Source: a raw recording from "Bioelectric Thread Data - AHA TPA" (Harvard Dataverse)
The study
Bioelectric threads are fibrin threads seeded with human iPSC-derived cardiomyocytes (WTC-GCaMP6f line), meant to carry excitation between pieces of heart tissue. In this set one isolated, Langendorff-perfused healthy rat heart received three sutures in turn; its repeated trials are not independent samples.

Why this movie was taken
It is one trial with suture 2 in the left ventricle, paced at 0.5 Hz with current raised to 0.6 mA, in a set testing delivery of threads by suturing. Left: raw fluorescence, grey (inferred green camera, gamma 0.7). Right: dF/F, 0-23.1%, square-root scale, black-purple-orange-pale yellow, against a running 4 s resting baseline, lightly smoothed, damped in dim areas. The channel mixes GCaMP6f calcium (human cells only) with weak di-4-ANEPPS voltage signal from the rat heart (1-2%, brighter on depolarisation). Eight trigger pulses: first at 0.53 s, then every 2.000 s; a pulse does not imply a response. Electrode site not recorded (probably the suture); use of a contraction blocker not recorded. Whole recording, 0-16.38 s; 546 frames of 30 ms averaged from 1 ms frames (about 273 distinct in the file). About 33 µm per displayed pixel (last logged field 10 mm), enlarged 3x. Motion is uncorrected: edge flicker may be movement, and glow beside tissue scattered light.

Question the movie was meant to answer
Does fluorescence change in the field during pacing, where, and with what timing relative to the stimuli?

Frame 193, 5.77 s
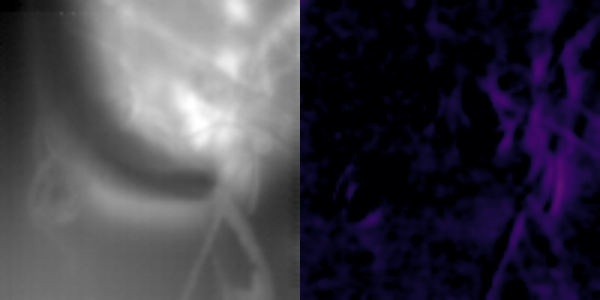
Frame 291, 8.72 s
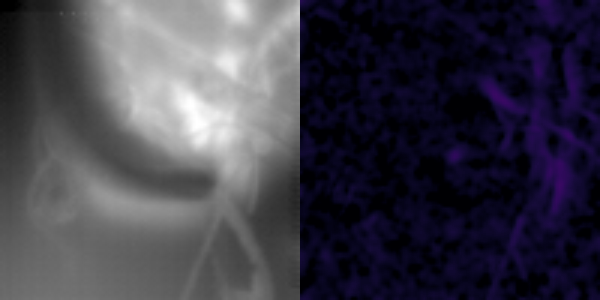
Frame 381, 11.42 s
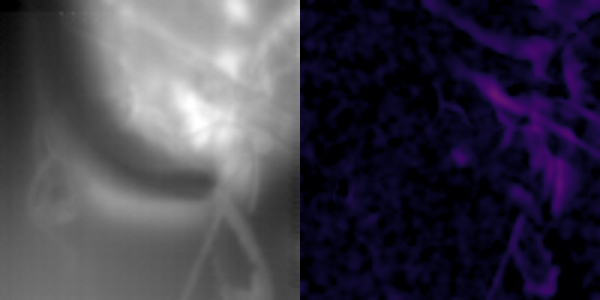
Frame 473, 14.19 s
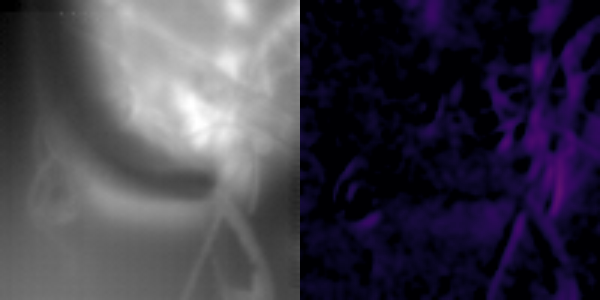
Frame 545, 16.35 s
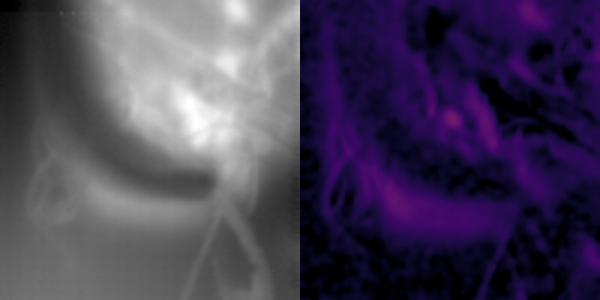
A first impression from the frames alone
Human-like calcium focus in muscle beating at 3 Hz fires only every 5-6 s. Seen: a round focus about 0.5 mm wide glows around 4.3-5.6 s, near 9.8 s and again at 15.87-16.35 s, in the same place each time, while the muscle keeps flashing every 0.34 s. Established knowledge: cells well coupled by gap junctions to muscle firing at 3 Hz should be driven, or held depolarised, by it. Inference: if these are GCaMP6f cells, their rare and irregular firing is evidence of poor host-to-graft coupling at this place, which is directly relevant to a conduction-bridging thread. An alternative is that each glow is a short burst in which several host beats do capture the cells and their calcium transients fuse.

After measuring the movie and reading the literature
Spot in rat heart skips most heartbeats
A half-millimetre spot in one beating rat heart, probably human heart cells left by a stitched-in thread, brightened only 10 times in about 49 seconds while the heart beat three times a second, so it is not driven beat for beat, as expected for freshly placed cells.

What cannot be tested comes first: there is no histology, ECG or 1 ms data, so cell identity and junctions are inferred.

The spot is real. A round focus about 0.5 mm across brightens 3-4% over its surroundings three times in this movie, for about 0.7 s each. It repeats at the same pixel in 015 (three glows) and 017 (four), and gives none of full size in 013 and 014. That is 10 glows in about 145 beats, from one heart and one suture. Smaller events also occur. Intervals of 2.3-6.3 s replace the reader's 5-6 s.

Display processing did not make it: the glow is in the raw grey panel, and 30 ms averaging cannot create a 0.7 s event, though it hides fast detail. Running-baseline subtraction affects only dF/F. Shift is at most 0.12 native pixel. The same detector fired at 1-2 of 43 control muscle sites per movie. In 015-017 this was one textured site, once each, coinciding in 016 with a tissue shift.

The focus is not driven beat for beat, since most beats give no glow. The quiet 3 Hz ripple matches controls; a ripple of a third of a glow would be seen, one of 5-10% would not. Glow phases are loosely clustered (R 0.49, p 0.09), below what tight locking would give (0.71 or more), and ignore pacing pulses. With ten events a loose host influence remains possible.

The reader's alternative, fused captured beats, fits the shape. Its gap is 0.28-0.32 s in all ten, against a beat of 0.335 s; the same fit on synthetic fused beats returned 0.338 s. This counts against it, assuming thread-like kinetics.

Best explanation: a small human-cell island on the buried thread's path, firing spontaneously. Nearby foci C and D brighten close to six of seven measured thread events, and the record reports cell shearing. In 015 the focus fires three times with the thread silent. Against a plain muscle island: the slow rise, 0.36-0.51 s against 0.21 s in the thread, which fits asynchronous, damaged or non-muscle cells as well. Why A became active only after the electrode was moved is unknown.

So 'poor coupling' is supported only as absence of 1:1 drive. It says little about the thread, since a suture placed in an excised heart has little time to join it (inference). The nearest paper, PMC12477673, already shows acute human tissues firing slowly and mostly independently in rabbit hearts; uncoupled grafts are also known in rat and guinea pig. What is new is only the setting.

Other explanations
1) Burst of two or more captured beats, fused (~7%). For: two thread-shaped transients fit 10/10 A glows (R2 0.95-0.99); phases cluster loosely. Against: fitted gap 0.28-0.32 s in 10/10 (B 0.26-0.27 in 3/3), all below the 0.335 s beat. In a synthetic test with true 0.335 s gap the fit returned 0.338 (5-95%: 0.305-0.357). Single glows overlap that range, but ten all below 0.335 do not look like it. Weakness: the test assumes the focus has the thread's waveform.
2) Non-muscle or damaged human cells with slow release or waves (~12%). For: slow dome. No wave resolved. Not separable here.
3) Movement or focus (~2%). Against: fixed round spot, visible raw, shift <=0.12 px, no relation to lower-edge signal (p 0.18). But one textured site, (67,31), did give an event of this size once per movie.
4) Rat dye signal (~1%): wrong size and duration.
5) Pacing response (~3%): pulse phase R 0.08. A slow effect of moving the electrode is untested.

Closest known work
Nearest: PMC12477673 (opened: title to early Methods and keyword passages). hiPSC-CM mini-tissues acutely put into Langendorff rabbit hearts fire slowly (0.34 Hz), independently or with intermittent 2:1-4:1 entrainment, attributed to field effects. Same: acute human graft, slow calcium events in a fast host. Differs: rabbit, mini-tissue, Cal520, ECG, entrainment found by Rayleigh test. Left as new: only the setting, a ~0.5 mm focus beside a sutured fibrin thread in rat.
PMC4498815 (opened, passages): hESC-CM epicardial patches in rat uncoupled at 4 weeks, one with separately firing sub-regions; intramyocardial grafts 1:1.
PMC7523067 (opened, passages): GCaMP3 grafts in guinea pig firing independently of host and stimuli, two regions uncoupled from each other.
PMC6004416, PMC5003011 (not opened; search openings only): hPS-CM fibrin microthread; hMSC-seeded fibrin sutures in rat infarct.

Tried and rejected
Fused-beat fit with a free kernel at every beat: fits well (R2 0.95-0.99) but too flexible, so replaced by the two-kernel gap fit with a synthetic power check. Ripple simulated from the focus's own waveform (0.48) discarded: kernel truncated; thus ripple sensitivity for a slow focus waveform is unknown. Beat timing for 017 in a check was poor (0.10 s) and was redone beat by beat (intervals 0.31-0.33 s). Near-annulus drift was above the median at 10/10 glows, against my reading, but the annulus receives the glow's own halo; far muscle showed 3/10. No wave inside the focus resolved.

